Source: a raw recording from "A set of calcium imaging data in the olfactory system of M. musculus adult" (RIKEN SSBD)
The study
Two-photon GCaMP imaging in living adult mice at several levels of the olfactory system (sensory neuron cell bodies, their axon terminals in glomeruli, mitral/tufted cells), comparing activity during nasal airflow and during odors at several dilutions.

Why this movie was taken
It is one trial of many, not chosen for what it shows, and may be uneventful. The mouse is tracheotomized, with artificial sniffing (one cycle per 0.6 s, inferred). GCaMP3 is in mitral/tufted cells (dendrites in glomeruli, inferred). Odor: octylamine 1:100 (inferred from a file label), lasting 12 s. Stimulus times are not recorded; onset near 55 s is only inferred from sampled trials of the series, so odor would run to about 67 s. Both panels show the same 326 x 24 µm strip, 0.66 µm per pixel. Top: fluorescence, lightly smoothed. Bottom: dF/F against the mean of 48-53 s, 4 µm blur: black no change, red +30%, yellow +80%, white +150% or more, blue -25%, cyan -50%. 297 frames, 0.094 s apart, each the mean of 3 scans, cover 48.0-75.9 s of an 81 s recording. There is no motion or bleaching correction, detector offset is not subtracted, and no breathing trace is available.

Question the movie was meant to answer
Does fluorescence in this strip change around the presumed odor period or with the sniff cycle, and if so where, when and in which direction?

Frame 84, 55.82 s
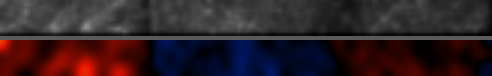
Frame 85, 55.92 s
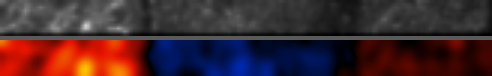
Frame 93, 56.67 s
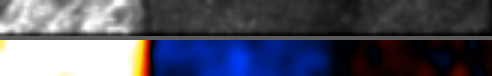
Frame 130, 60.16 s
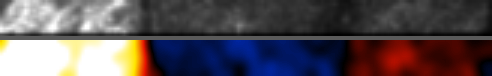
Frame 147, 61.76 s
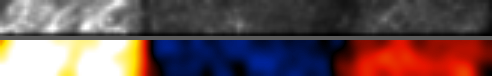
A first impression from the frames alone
Suppression lasts 12 s and does not depend on how active the neighboring glomerulus is. Seen: calcium falls below reference from 55.2 s and stays low until about 67.2 s. Suppression does not weaken in step with the first glomerulus's decline after 63 s, and does not return when the first is highly active again at 69.5-70.3 s. The fall also begins before the first visibly rises, though its first 0.1-0.2 s could be a resting sniff trough. Inference: inhibition from glomeruli outside the strip, or sensory drive lost because the odor antagonizes airflow-driven receptors, fits better than inhibition by the adjacent glomerulus.

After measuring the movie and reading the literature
Quieted glomerulus does not simply follow its neighbor
In four of four recordings of one spot in a mouse's smell center, a quieted unit was dimmer during the smell than after it at the same activity level of its excited neighbor, so that neighbor's activity at the moment is probably not the whole cause; what is the cause was not tested.

The tests that would name the cause (sensory terminals, receptor block, wide field, blank or other odor) could not be run, so the mechanism is untested. What follows concerns one strip, one odor and four repeat trials.

A glomerulus of mitral/tufted dendrites (G2) beside a strongly excited one (G1) dims during the odor in 4 of 4 trials. In the main movie it falls to -0.18 and crosses back through zero at about 67.1-67.3 s. Its pixel pattern is kept and scaled to 0.75, with at most 0.6 pixel of shift in any sniff block, so this is dimming and not displacement.

The claim that suppression is independent of G1 is too strong. Depth shrinks by 40-70% as G1 declines, in 4 of 4, and stray light from G1 would hide still more of the early depth. With a free post-odor level, G1 and an odor box predict G2 equally well in 4 of 4.

The more telling test is the rebound of G1 after odor. At equal G1 level G2 is lower during odor than in the rebound in 4 of 4, by 0.124-0.144, beyond placebo differences in baseline. Haze-free pixel slopes agree in direction, 4 of 4. Three things weaken this: in the main movie the slope in the matched odor window is at baseline, not below it; slopes leave room for a small returning dip in 2 of 4; and the windows are short, late in the odor, and compared with a raised post-odor level.

G2 falls one to three frames before G1 rises in 3 of 3 testable trials, at three thresholds. Poor sensitivity of GCaMP3 to weak early G1 firing could produce part of that lead.

Processing: the movie is smoothed, averaged over 3 scans, gamma-coded and excerpted, without offset subtraction or motion correction. Averaging limits timing to about 0.1 s; offset makes true depth larger. Scan projection cannot make opposite changes in neighboring territories, but the uncorrected drift in 23 and 25 may affect sizes. Movie 25 also contains a frozen block.

So G1's momentary output is probably not the sole cause (0.7). Inhibition from unseen glomeruli, lost drive, or G1 inhibition with memory all remain. The nearest paper opened, PMC8059884, already describes sparse suppressed mitral/tufted glomeruli without a suppressed surround, and PMC6367436 finds inhibitory sources scattered regardless of distance. What is left is the matched-neighbor comparison, a new example of a known kind. The probable source paper was not readable and may show these trials.

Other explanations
1. Adjacent G1 alone, with memory (post-inhibitory rebound, adapted interneurons, or different G1 cells active in the rebound, which is mainly seam-side). For: within-odor correlation 4 of 4; fits tie once the post level is free, 4 of 4; possible rebound dip 2 of 4. GCaMP3 may also miss weak early G1 spiking, so the onset lead is soft. Against: matched test 4 of 4, onset order 3 of 3. About 25%.

2. G3 alone. For: same onset frame 3 of 3. Against: G3 reaches about +0.5 at 62-64 s without G2 deepening. About 5%.

3. Loss of drive versus inhibition from unseen glomeruli. Untested; see best explanation.

4. Motion, focus, bleaching. Movie 24 shift at most 0.6 px; 22 at most 0.6; but 23 drifts 2.65 px and 25 2.2 px in x and 0.8 px in y. Shift-tolerant pixel slopes keep the odor-rebound difference. G2 ends above baseline in 4 of 4, so late zero lines are uncertain. Movie 22 also sags about 0.05 before odor. Under 5% as cause of the suppression; drift could contribute to the size of the matched difference.

5. Stray light from G1. It would raise G2 and hide early depth, so true weakening with G1 is stronger than the raw trace shows. It cannot make the matched difference if equal G1 gives equal haze.

6. Resting sniff trough. Subtracted; order unchanged at three thresholds.

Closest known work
Nearest that I opened: PMC8059884 (passages). Glomerular mitral/tufted calcium with glutamate imaging, sparse suppressed responses, no widespread suppression around excited glomeruli, often with reduced glutamate; in anesthetized mice suppressed calcium 1.8% vs suppressed glutamate 0.7%, leaving room for inhibition. Same: suppressed mitral/tufted glomeruli. Differs: 2-8 s odors, and no matched-neighbor comparison in the passages read. Left as new: the same-strip comparison at equal neighbor level during odor and off-rebound, 4 trials.
PMC6367436 (passages): inhibitory spots for mitral/tufted spiking scattered regardless of distance up to 1 mm; light stimulation, not odor imaging.
PMC11908152 (passages): suppressed mitral/tufted glomeruli in awake mice, suppression scaling with population excitation; discusses Economo et al. 2016, not read.
PMC7335155 (passages): antagonism between odors in sensory neurons; cites Inagaki et al. 2020, not read.
PMC13116878 (passages): airflow contributes to basal glomerular activity; graded decreases possible.

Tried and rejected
Motion and focus as cause. Distance gradient inside G2: none evident (a check plot). Regression of box against G1: tied with a free post-odor level, box better without. Second G2 dip at the rebound: raw 0.01-0.02 below the level 1 s earlier; against trial end -0.018 (22), -0.096 (23), -0.012 (24), +0.015 (25); pixel slopes leave a small dip possible in 24 and 23. Corrected from the first version: movie 24 shift is up to 0.6 px per block, not 0.3; 'G1 explains as much as the box' holds only with a free post level; probabilities lowered. One script failed and was rerun.

